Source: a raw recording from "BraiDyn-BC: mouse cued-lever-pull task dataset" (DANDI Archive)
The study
25 water-restricted, head-fixed mice were imaged over 15 sessions while learning to pull a lever with the right forelimb within 1 s of a tone, for a water drop. The collection relates cortex-wide activity to movement and learning.

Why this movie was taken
One of many routine sessions, not chosen for what it shows. Awake female VGluT1-Cre::Ai162 mouse, 124 days old, training day 8 (39 of 126 trials rewarded). GCaMP6s in excitatory neurons reports population calcium, not single cells, through intact skull. Olfactory bulbs top, visual cortex bottom, left hemisphere left (possibly rotated or mirrored). Left panel: blue-excited fluorescence, motion-corrected, fixed contrast. Right panel: blue minus violet dF/F against each pixel's 25th percentile in this clip, -5.6% (black) to +34.2% (white); some vessel signal may remain. Excerpt 0 to 59.4 s, 199 frames, about 0.3 s each (9 raw frames averaged). Scale not recorded. Tones (0.2 s): missed at 3.9, 8.5, 13.1 s; followed by a successful pull at 18.0, 29.9 s. Water: 18.4, 30.2 s. Longest pulling bouts, with licking: 18.4-22.4, 30.1-34.0 s; shorter bouts, some with licks, between these and until 58.3 s. Load-sensor body movement was also recorded.

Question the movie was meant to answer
Does activity across the dorsal cortex change around tones, pulls, licking and water, and if so where and when?

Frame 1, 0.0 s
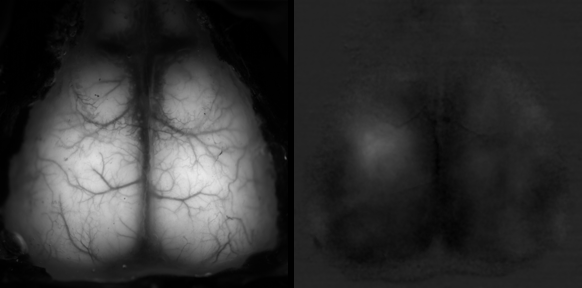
The dorsal cortex of an awake mouse is mostly quiet before the first tone, except for one active patch in the left hemisphere. Both hemispheres are seen through the skull, with the olfactory bulbs in front, visual cortex behind, and the sagittal sinus and branching surface vessels dark because blood absorbs light. Excitatory neurons carry GCaMP6s, so calcium entering as they fire raises fluorescence; each point pools many cell bodies and their processes, and the sensor's slow decay stretches brief bursts over a second or so.

In other work, motor and somatosensory cortex exchange signals through local and callosal connections, and each forelimb is represented mainly in the opposite hemisphere. The task tests how these areas respond as a thirsty mouse hears a tone, pulls with its right forelimb and licks for water.

The left patch, several percent above baseline, lies in central-lateral cortex, probably limb somatosensory cortex and perhaps adjoining motor cortex. The matching right region is only faintly raised, while midline and posterior cortex sit near or below baseline. With no tone yet, this one-sided activity could reflect a right-limb movement or posture, or spontaneous activity; one frame cannot separate these.

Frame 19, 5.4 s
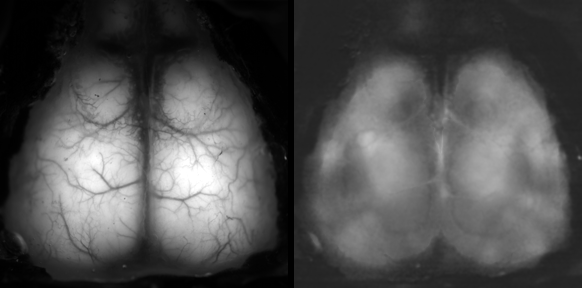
Excitatory neurons across both hemispheres become strongly active after the first tone, although the mouse misses this trial. Before it, activity shifts between areas: the left limb-area patch is gone by 0.9 s, when both frontal motor regions and posterolateral, probably visual, cortex are raised. Most of the cortex then quiets by 3.6 s, with weak posterior activity remaining.

The rise comes in two steps. At 4.2-4.5 s, within 0.6 s of tone onset, frontal and posterolateral areas rise on both sides, to about 8% frontally and 14% in left visual cortex, but frontal and lateral cortex is back at baseline by 4.8 s. A larger rise starts at 5.1 s and is nearly cortex-wide by 5.4 s, strongest (about 20%) in limb and trunk somatosensory and lateral cortex. The raw fluorescence brightens there too, supporting a real calcium increase, but the bright sinus and vessels show that blood signal contributes.

The first step could be tone-evoked, although a similar frontal and posterior pattern appeared at 0.9 s without a tone. The second, over a second after onset, suits arousal or a small limb or face movement: no pull or water accompanies it, and load-sensor body movement is only half the session average.

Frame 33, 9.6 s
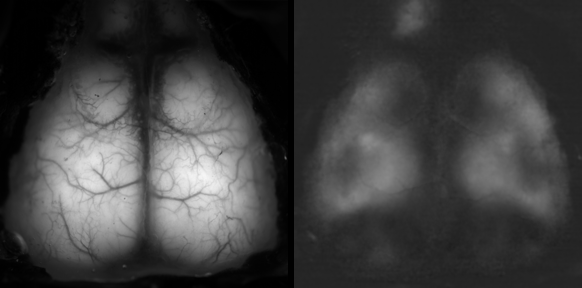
Excitatory activity narrows from the near cortex-wide surge into sustained, bilateral activation of limb and trunk somatosensory cortex, then subsides. Both central territories peak near 30% at about 6.0-6.9 s, with a right anterolateral focus, probably forelimb cortex, strong at 6.0 s. Frontal activity weakens, and visual and retrosplenial cortex falls close to baseline by 8.1 s. Nearly four seconds of strong central signal, to 9.3 s, suggests continued firing rather than sensor decay alone. Its source is unclear: load-sensor body movement drops to a tenth of the session average at 6-8 s, which argues against feedback from whole-body movement, leaving arousal, muscle tension or small paw and face movements. The two-sided pattern argues against a right-forelimb action alone.

The midline sinus brightens together with the surge and most at 7.2-7.8 s, and is probably residual blood signal rather than neurons. The left olfactory bulb stays raised through 9.6 s, perhaps with sniffing.

After the second missed tone, at 8.5 s, frontal and posterior areas rise only slightly at 9.0 s and fade by 9.6 s. A tone therefore does not reliably trigger the early, widespread rise, making an internal change such as arousal a likelier source of the first surge.

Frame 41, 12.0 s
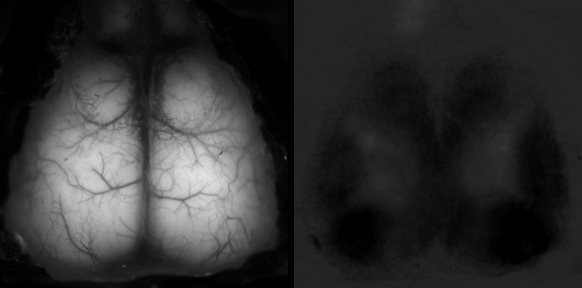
Excitatory activity across the dorsal cortex drops, briefly recovers, then falls to its quietest state so far. After weakening by 10.2 s, limb and trunk somatosensory cortex rises again on both sides at 10.8-11.1 s, to 10-15% and strongest in the forelimb areas, well below the first surge. No tone, water or pull falls here and load-sensor body movement is minimal, so spontaneous activity, arousal or a paw or face movement too small for that sensor could be the source.

Posterolateral visual cortex dips at 9.9 s, recovers with a small right-sided focus at 10.2-11.1 s, then falls well below baseline on both sides by 12.0 s. Lateral and frontal cortex dim too, while central somatosensory cortex stays nearest baseline. Reduced firing as arousal ebbs, plus calcium clearance, probably explains much of this, but dilating vessels can also lower the signal.

The sinus brightens briefly at 10.8 s, as the cortex rises, and is gone by 11.1 s, when cortex is still active. This separates a short-lived, probably vascular signal from the longer cortical calcium rise.

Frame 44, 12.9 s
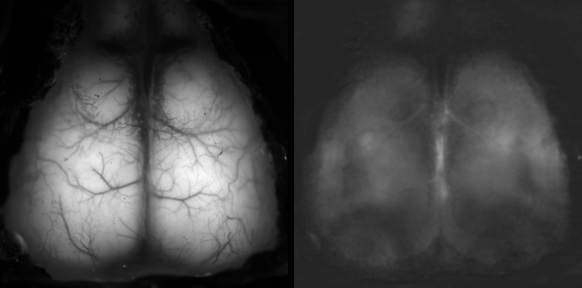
Excitatory neurons switch abruptly from near silence to widespread bilateral activity before the third tone (13.1 s), so that tone cannot be the cause. The quiet state deepens at 12.3 s, when central limb and trunk somatosensory cortex fades and lateral cortex stays far below baseline, lowest on the right. By 12.6 s both lateral territories, probably whisker or face somatosensory cortex, have rebounded together with limb cortex on both sides. By 12.9 s activity has spread through frontal and somatosensory cortex, strongest in right anterolateral, probably forelimb or face, cortex, while visual cortex only returns to slightly above baseline.

A spontaneous rise in arousal would explain this, as would a small whisker, face or paw movement with its motor commands and sensory feedback; load-sensor body movement is only a fifth of the session average, so a large movement is unlikely. The sinus and its tributary veins brighten abruptly with the onset at 12.6 s, so some of the uniform rise may be blood signal rather than calcium. The distinct regional foci are harder to explain that way.

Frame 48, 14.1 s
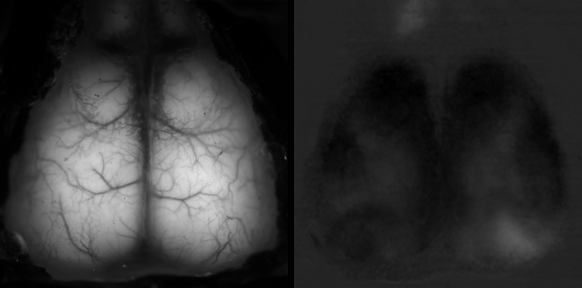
Excitatory activity peaks across both hemispheres, then collapses within a second, leaving one active area in right visual cortex. At 13.2 s, just after tone onset, frontal, somatosensory and visual cortex are all raised. Since the surge was already climbing, any tone-evoked part cannot be separated from it. The sinus flash fades while cortex keeps brightening, so much of the rise is probably calcium.

Frontal cortex fades first. Limb and trunk somatosensory cortex, with a left posterolateral band that is probably posterior parietal or the rear edge of whisker cortex, outlasts it through 13.8 s. Sensory feedback from a small movement could do this, but no pull is recorded and load-sensor body movement is low, so arousal alone remains possible. By 14.1 s frontal and lateral cortex are far below baseline; raw fluorescence dims too. This is fast for GCaMP6s clearance alone, so blood signal may deepen the fall.

Right visual cortex brightens as its left counterpart stays dim, which argues against global arousal at this moment. Left-eye input or spontaneous local activity could explain it. No reward-related signal is possible on this missed trial.

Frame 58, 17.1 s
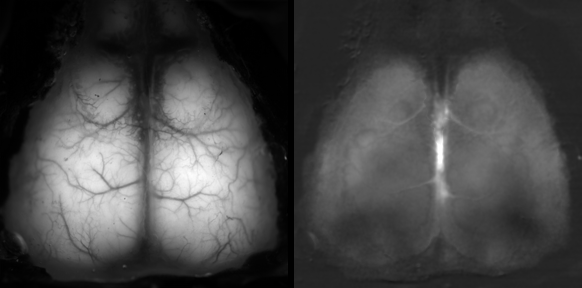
Excitatory neurons in right visual cortex fire a strong local burst, which then fades before a new cortex-wide rise begins. After weakening at 14.4 s, the right visual focus returns at 14.7 s while retrosplenial cortex on both sides, left medial frontal cortex and a small left lateral, probably whisker, area become active; lateral frontal cortex stays far below baseline. By 15.0 s right visual cortex exceeds the display range, with a weaker left visual focus and activity along the midline. The sinus stays dark, so this is probably calcium. Its fading over about a second fits a brief burst followed by GCaMP6s decay.

Visual and retrosplenial cortex are reciprocally connected in other work (PMC7438634), so spontaneous network activity is plausible, though visual input or an eye movement could also contribute.

Frontal cortex rises slightly at 16.5 s. By 17.1 s most cortex is raised, visual cortex least, before the 18.0 s tone. The sinus and its veins flash again, so blood signal probably inflates this diffuse rise. No pull or lick accompanies it and load-sensor body movement is only a fifth of the session average, so arousal or anticipation fits better than a large movement.

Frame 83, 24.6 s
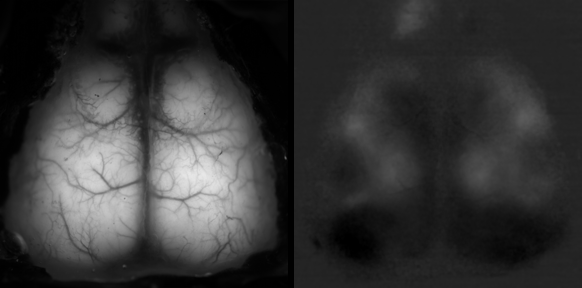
Excitatory neurons in limb and trunk somatosensory cortex are already strongly active before the first rewarded trial and stay so through most of its pull-and-lick bout. By 17.7 s, before the 18.0 s tone, both central territories, the forelimb areas and lateral foci, probably face or mouth cortex, stand near 20%, so tone, pull and water did not start this rise. Arousal or preparation is plausible: in other mice, limb somatosensory cortex was generally the area most informative about upcoming lever pulls (PMC9671502). The lateral foci then weaken, while central activity builds to nearly 30% by 20.4-21.0 s, as load-sensor body movement rises to three times the session average; limb and postural feedback may sustain it. Its near symmetry suggests that more than the right forelimb is engaged.

Visual and retrosplenial cortex and a posterolateral band, probably posterior parietal or the rear edge of whisker cortex, strengthen at 20.4-21.0 s, so arousal or visual input may add a later component. Central activity falls from 21.6 s, before the bout ends at 22.4 s. At 22.2 s the sinus is dark but central cortex remains bright, supporting real calcium.

A second, smaller rise at 23.4-24.0 s, strongest in left forelimb cortex, begins just before a short pull-and-lick bout (23.6-24.0 s). By 24.6 s visual cortex falls below baseline, leaving weak central and anterolateral foci; the left olfactory bulb stays raised, perhaps with sniffing.

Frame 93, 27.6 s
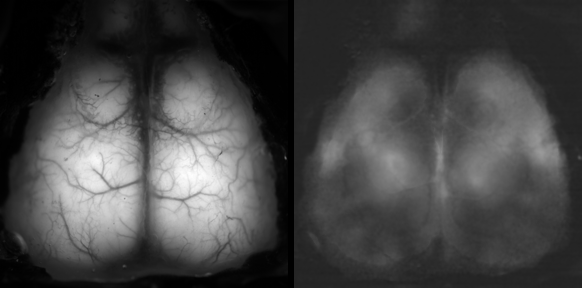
Excitatory neurons pass through a brief lateral burst and a deep quiet state, then become active across both hemispheres, all before the 29.9 s tone. Limb somatosensory activity lingers at 25.2 s and fades by 25.5 s. At 25.8-26.1 s, a band wraps the lateral and posterior edges of the dimmer, probably whisker, area on both sides, with weaker frontal foci. The sinus is dark, so this is probably calcium in face or mouth, auditory or secondary somatosensory cortex and posterior parietal cortex. It coincides with a short pull-and-lick bout (25.7-26.0 s), so mouth or limb activity is a plausible source, though one bout cannot establish it.

The band fades by 26.7 s, and at 27.0 s nearly all cortex drops far below baseline, visual cortex most. By 27.3-27.6 s, limb and trunk somatosensory cortex and lateral, probably face or mouth, areas lead a widespread rise. No pull or lick is recorded then, so arousal, or movement of another kind, is the likelier source; the bright sinus and veins mean blood signal probably inflates the diffuse part. The sequence resembles that at 12.0-12.9 s: deep quiet, then an abrupt surge without a preceding tone.

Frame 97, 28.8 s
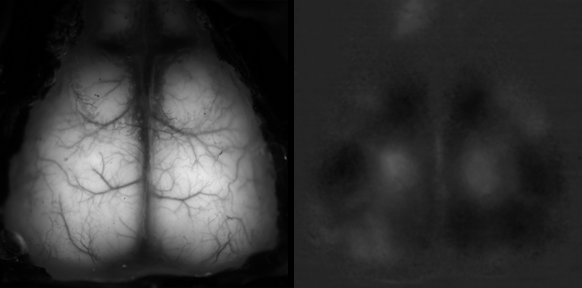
Excitatory neurons in limb and trunk somatosensory cortex carry the surge to a bilateral peak at 27.9 s, then outlast the rest of the cortex as it quiets, all before the 29.9 s tone. The sinus flash fades just as these territories brighten, so the peak is probably mostly calcium, although the diffuse rise around it remains less certain.

Frontal and lateral activity weakens by 28.2 s and is mostly gone by 28.5 s, apart from a right anterolateral, probably forelimb or face, focus. By 28.8 s the central foci are faint, while medial frontal, probably secondary motor, cortex and the lateral whisker areas lie a few percent below baseline; weak activity remains in left visual cortex. Medial frontal cortex was already among the least active areas at the peak, so sustained motor planning there is unlikely. The left central focus lies behind and medial to the forelimb area, so it is probably hindlimb or trunk cortex. Its persistence could be postural feedback or slow GCaMP6s decay after stronger firing, but no pull or lick is recorded and load-sensor body movement is low by 28-30 s. A blood signal may deepen the dips elsewhere.

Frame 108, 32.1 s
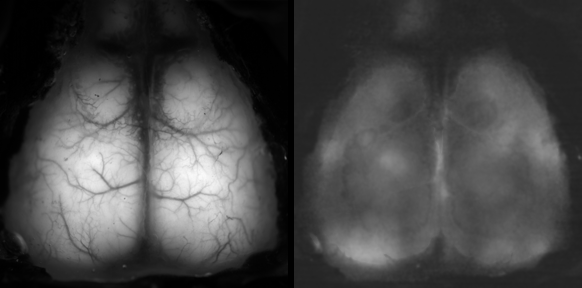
Excitatory neurons respond differently in this second rewarded trial: after a brief lateral and frontal rise, limb and whisker somatosensory cortex falls quiet while visual cortex stays active. In the interval starting at 29.7 s, which contains the 29.9 s tone only near its end, frontal cortex and the band around both whisker areas already brighten over a dark sinus, so this is probably calcium that at least partly precedes the tone. Preparation or spontaneous activity could start it, with auditory input or the starting pull adding to it by 30.0 s; a similar band accompanied a short pull-and-lick bout at 26.1 s.

Around the water drop at 30.2 s, visual cortex rises on both sides, strongest on the right at 30.3 s (about 14%), and the left limb focus fades. By 31.5 s central-lateral cortex is far below baseline although the pull-and-lick bout continues and load-sensor body movement is twice the session average, so vigorous movement does not by itself keep limb cortex raised. Reduced firing is plausible, though a blood signal may deepen the dip.

By 32.1 s activity rebounds cortex-wide, strongest in lateral, probably face or mouth, and left visual cortex. The sinus brightens sharply too, so blood signal probably inflates the diffuse part.

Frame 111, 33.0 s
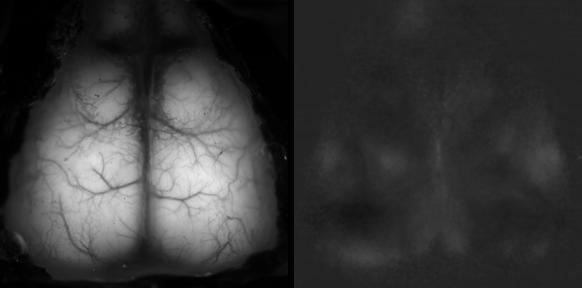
Excitatory activity contracts from the cortex-wide rebound to a few foci while the second rewarded pull-and-lick bout continues. The sinus flash largely fades by 32.4 s, and the diffuse rise is nearly gone by 32.7 s, including in frontal cortex. That is fast for GCaMP6s clearance, supporting the view that blood signal inflated it.

Lateral foci, probably face or mouth cortex, outlast it on both sides, brightest on the right, and still stand above their surroundings at 33.0 s. Sensory feedback from licking is a plausible source. The left central focus also persists, with only a faint right counterpart. It lies behind and medial to the left forelimb area, so it is more probably hindlimb or trunk cortex, which makes right-forelimb feedback a weak explanation; the same focus was present at 28.8 s without a pull.

Left visual activity shrinks to a weak posterior remnant, while cortex just in front of it, probably posterior parietal or higher visual, falls below baseline. Retrosplenial cortex stays slightly raised. Reduced local firing could explain the dip, but blood signal may contribute.

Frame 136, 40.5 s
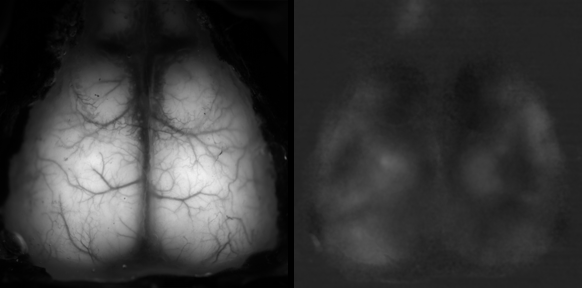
Excitatory activity passes between cortical networks as the rewarded bout ends, instead of settling. Limb, lateral and frontal cortex is already below baseline at 33.3-33.9 s, before the bout ends at 34.0 s; small lateral foci, clearest on the left, remain at 34.2 s. By 36.6 s retrosplenial, medial frontal and visual cortex are raised while limb, face and lateral frontal cortex lies far below baseline. The sinus is dark, so the midline rise is probably calcium; blood signal may deepen the lateral dip. This opposition does not mark a lull in movement: a short pull-and-lick bout runs from 36.3 to 36.8 s, and load-sensor body movement is above average.

Right visual cortex is active at 36.0-36.3 s, before retrosplenial cortex rises, and more strongly at 38.1 s, after it. With no fixed order, both shared network activity and visual input remain possible. At 39.0 s both whisker areas, the right about twice as strongly, and medial frontal cortex are active together, perhaps as a whisking sensorimotor circuit; the left area matches where whisker stimulation activated this mouse's cortex in a separate anaesthetised recording. The pattern then nearly reverses: limb cortex peaks at 39.9 s, before the 40.3 s pull, and at 40.5 s it and the rim around the whisker areas are still raised as medial frontal cortex dims. That timing suits preparation or another movement better than feedback from this bout. The left olfactory bulb also recovers.

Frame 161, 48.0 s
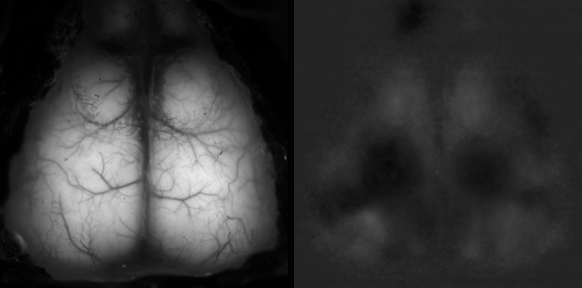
Excitatory activity keeps alternating between somatomotor and other networks, with no tone or water to drive it. By 41.4-41.7 s limb, lateral and frontal cortex has fallen far below baseline while left visual cortex is active, with only a weak right counterpart. A surge follows at 42.0-42.6 s in limb, lateral, frontal and visual cortex, peaking near 14% in right forelimb cortex at 42.3 s. It starts before the 42.4 s pull, so preparation or arousal fits its onset. By 42.9 s, with pulling still under way, limb cortex has sunk almost to baseline and medial frontal and both whisker areas are low.

Retrosplenial and medial frontal cortex rise at 43.5 s while limb cortex stays low. At 44.4 s activity is raised cortex-wide, strongest in frontal and anterolateral, probably forelimb, face or mouth, cortex, half a second before the 44.9-45.3 s pull-and-lick bout, so feedback from that bout cannot explain it. Blood signal may inflate the diffuse part, as the sinus and veins brighten too. The activity has largely subsided by 45.6 s, and faint limb activity outlasts visual cortex at 46.8 s.

By 48.0 s medial frontal and left visual cortex are raised as both limb areas drop, reversing 40.5 s. A brief pull at 47.5 s falls in this limb-quiet phase, so pulling does not require raised limb cortex. The left olfactory bulb loosely follows limb cortex here, so it may track breathing or a blood signal rather than sniffing alone.

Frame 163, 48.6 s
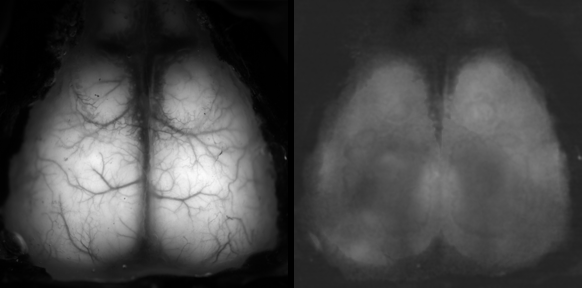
Excitatory neurons in frontal cortex lead a new cortex-wide rise, with limb somatosensory cortex joining last and no tone or water to trigger it. At 48.3 s both frontal regions brighten, most on the right, with weaker rises in lateral, probably whisker or face, cortex and along the midline, while both central limb areas are still just below baseline and dimmer than their surroundings. By 48.6 s activity is widespread, with foci in right frontal, right lateral, left visual and retrosplenial cortex. Limb areas have rebounded but remain among the dimmest, apart from a small left focus.

Unlike the surge at 27.6 s, which limb and face areas led, this order suits arousal or motor preparation before limb activity. No pull or lick is recorded at this moment, the last being the brief pull at 47.5 s, and load-sensor body movement is below average, so a movement remains a guess. The anterior sinus stays dark, so the frontal rise is probably calcium; farther back the sinus is no longer darker than cortex, so blood signal may inflate the diffuse and retrosplenial parts. The left olfactory bulb begins to recover as limb cortex rises.

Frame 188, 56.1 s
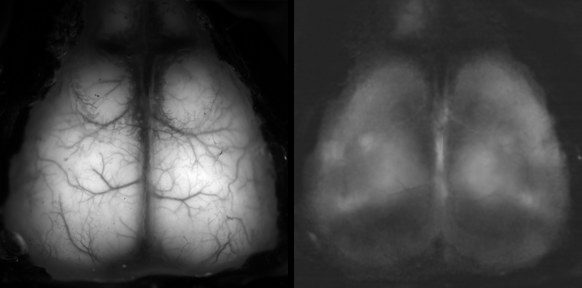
Excitatory neurons in limb and trunk somatosensory cortex take over from the frontal-led rise and remain active on both sides for over six seconds, without tone or water. By 49.8 s both central territories are near 28%, with smaller foci in anterolateral, probably forelimb, and lateral, probably face or mouth, cortex on both sides. This order suits arousal or motor preparation followed by limb activity. Only brief pulls fall here (50.9, 52.9-53.1, 55.0-55.4 s) and load-sensor body movement stays below the session average, so six seconds of feedback from pulling or body movement is unlikely; sustained arousal, muscle tension or small paw movements are alternatives. Medial frontal cortex dims meanwhile, so continued activity there is not needed.

Central activity weakens to about 12% at 52.2 s, when the left forelimb focus stands out. It starts to recover at 52.5 s, before the 52.9 s pull, and reaches about 24% by 53.7 s. The sinus is bright at 53.7 s but hardly brighter than nearby cortex at 54.9 s while central cortex stays active, favouring calcium.

Visual cortex falls below baseline at 52.2 s and again at 55.5 s, arguing against uniform arousal, though blood signal may deepen these dips. Central activity dips at 55.5 s too, after the third pull, and is recovering by 56.1 s, with probable posterior parietal bands nearly as active.

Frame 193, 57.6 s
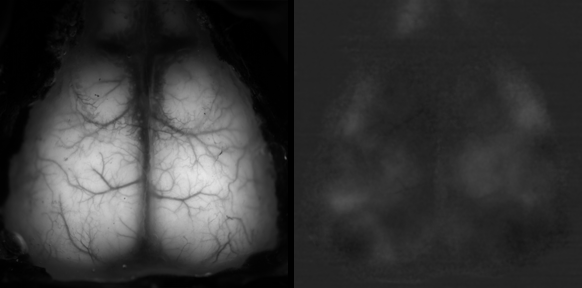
Excitatory neurons in limb and trunk somatosensory cortex surge once more on both sides, then most of the cortex quiets within about a second, with no tone or water. The central territories peak near 20% at 56.4-56.7 s. The sinus brightening at 56.1 s fades by 56.4 s as they strengthen, favouring calcium. The surge leads a pull bout that starts at 57.3 s, and the cortex quiets just as pulling begins, so preparation or arousal is more plausible than feedback from it; load-sensor body movement is less than half the session average.

Central cortex falls in step on both sides, from 18% to 5% on the left and 21% to 8% on the right between 56.7 and 57.3 s. The left forelimb focus falls too, while both probable posterior parietal bands and a small left visual focus persist longer. Left limb cortex, opposite the pulling limb, therefore shows no extra activity as the bout starts. By 57.6 s weak anterolateral, probably forelimb or face, foci remain, with right central and left parietal remnants. The fall, seen in raw fluorescence too, is fast for GCaMP6s clearance alone, so blood signal may deepen it.

The left olfactory bulb stays raised throughout, weakening its proposed shared source with limb cortex.

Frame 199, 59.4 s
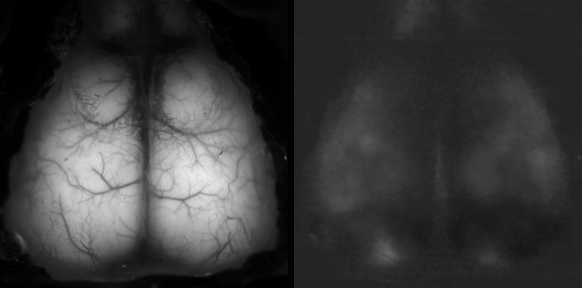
Excitatory neurons across the dorsal cortex fall into another deep quiet state and rebound within a second, again without a tone or water. Frontal and lateral cortex drop furthest by 58.2 s, while the last pull bout is still under way and a small right posterior visual focus persists. Central limb and trunk territories reappear first at 58.5 s, joined at 58.8 s by frontal cortex and lateral, probably face or mouth, areas. That bout ends at 58.3 s, so the surge could be arousal, delayed feedback or another movement; load-sensor body movement stays below the session average.

The sinus and its tributaries brighten with the onset, so blood signal probably inflates the diffuse rise. By 59.1 s the sinus has faded considerably while limb cortex, a left forelimb focus and the rims around the whisker areas stay active, favouring calcium there.

By 59.4 s these weaken, and left posterior visual cortex stands out, with a weaker right counterpart. Cortex just in front stays low, suggesting local visual activity, spontaneous or evoked. The clip ends without tying its large surges to tone, reward, pulling or load-sensor movement alone; arousal or unrecorded paw, whisker and face movements remain the main candidates.

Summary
Excitatory neurons in linked frontal, somatosensory, visual and retrosplenial cortex raise GCaMP6s fluorescence when they fire; each point pools many cells. In this mouse, activity kept switching between cortex-wide surges, regional patterns and deep quiet. Surges came at about 5.1-9.3 s, 12.6-13.8 s, 17.1-22 s, 23.4-24.0 s, 27.3-28.2 s, 32.1 s, 42.3 s, 44.4 s, 48.6-55 s, 56.4 s and 58.5-59.1 s. Limb and trunk somatosensory cortex often outlasted the others on both sides (6-9, 28.8 s), and stayed active through most of 48.9-56.7 s. Body movement does not readily explain this: in two-second averages cortical activity was unrelated to the load sensor (r about 0), and the largest limb signals at 6-8 and 49-55 s came while the sensor read low. Arousal, muscle tension or small paw and face movements remain possible. Between surges, visual cortex sometimes fired locally (15.0, 38.1, 59.4 s), and medial frontal cortex was raised while limb cortex was low (36.6, 48.0 s). The two rewarded bouts differed: central cortex stayed active through most of the first, but central-lateral cortex fell far below baseline by 31.5 s in the second. Sinus flashes coincide with surges and probably mark residual blood signal, which may inflate diffuse rises; blood may also deepen the dips.

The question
Partly. Dorsal cortex changes around task events, but specific responses cannot be isolated. After the missed tone at 3.9 s, frontal and posterior cortex rose briefly at 4.2-4.5 s and a larger surge began at 5.1 s; after that at 8.5 s there was only a slight rise (9.0 s); before that at 13.1 s a surge was already under way. In the first rewarded trial, limb, forelimb and lateral cortex had reached about 20% by 17.7 s, before the 18.0 s tone, and central cortex grew to nearly 30% during pulling and licking. In the second, frontal and lateral cortex rose in the 0.3 s interval containing the 29.9 s tone, then visual cortex at 30.3 s. Around the starts of the 15 pull bouts, lateral cortex rose by about 2% on average and limb cortex less, no more than chance timing could give. Water and licking overlap with pulling, and there are only two rewarded trials. Surges without a preceding tone or water (27.6, 48.6, 58.8 s) favour internal state or preparation; in other mice, limb cortex activity predicts pulls (PMC9671502). Aligning many trials to each event would be needed.

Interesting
1. Deep quiet gave way to abrupt bilateral surges within about a second (12.0-12.9, 27.0-27.6, 58.2-58.8 s). This could mark a jump in arousal or preparation. None had a recorded pull at its onset, and load-sensor movement was below average in all three. In recordings of two other mice, cortical activity did follow that sensor (r about 0.7-0.9), so this mouse's mismatch deserves a check across its sessions. Confidence is moderate, because blood signal may deepen the quiet and inflate the rise. Pupil and paw, whisker and face video, with better blood correction, would test it.

2. Strong right visual bursts occurred near retrosplenial activity (15.0, 38.1 s). They could reflect a shared network, as the two areas are reciprocally connected (PMC7438634), or visual input or an eye movement. Right visual foci were present before retrosplenial activity (14.1 and 36.3 s) as well as after it, so neither leads consistently. Confidence is low to moderate; eye tracking, recordings in darkness and lagged correlations across sessions would help.

3. The left olfactory bulb varied far more than the right, dimming at 48.3 s and brightening with or about 0.3-0.6 s after limb cortex. Sniffing is possible, but the right bulb is only about half as bright, the display damps dim pixels, and its weak signal partly follows the left, so the one-sidedness is probably optical. A blood signal could also contribute. Confidence is low; respiration recording, separate violet traces and nostril-specific odours would test this.

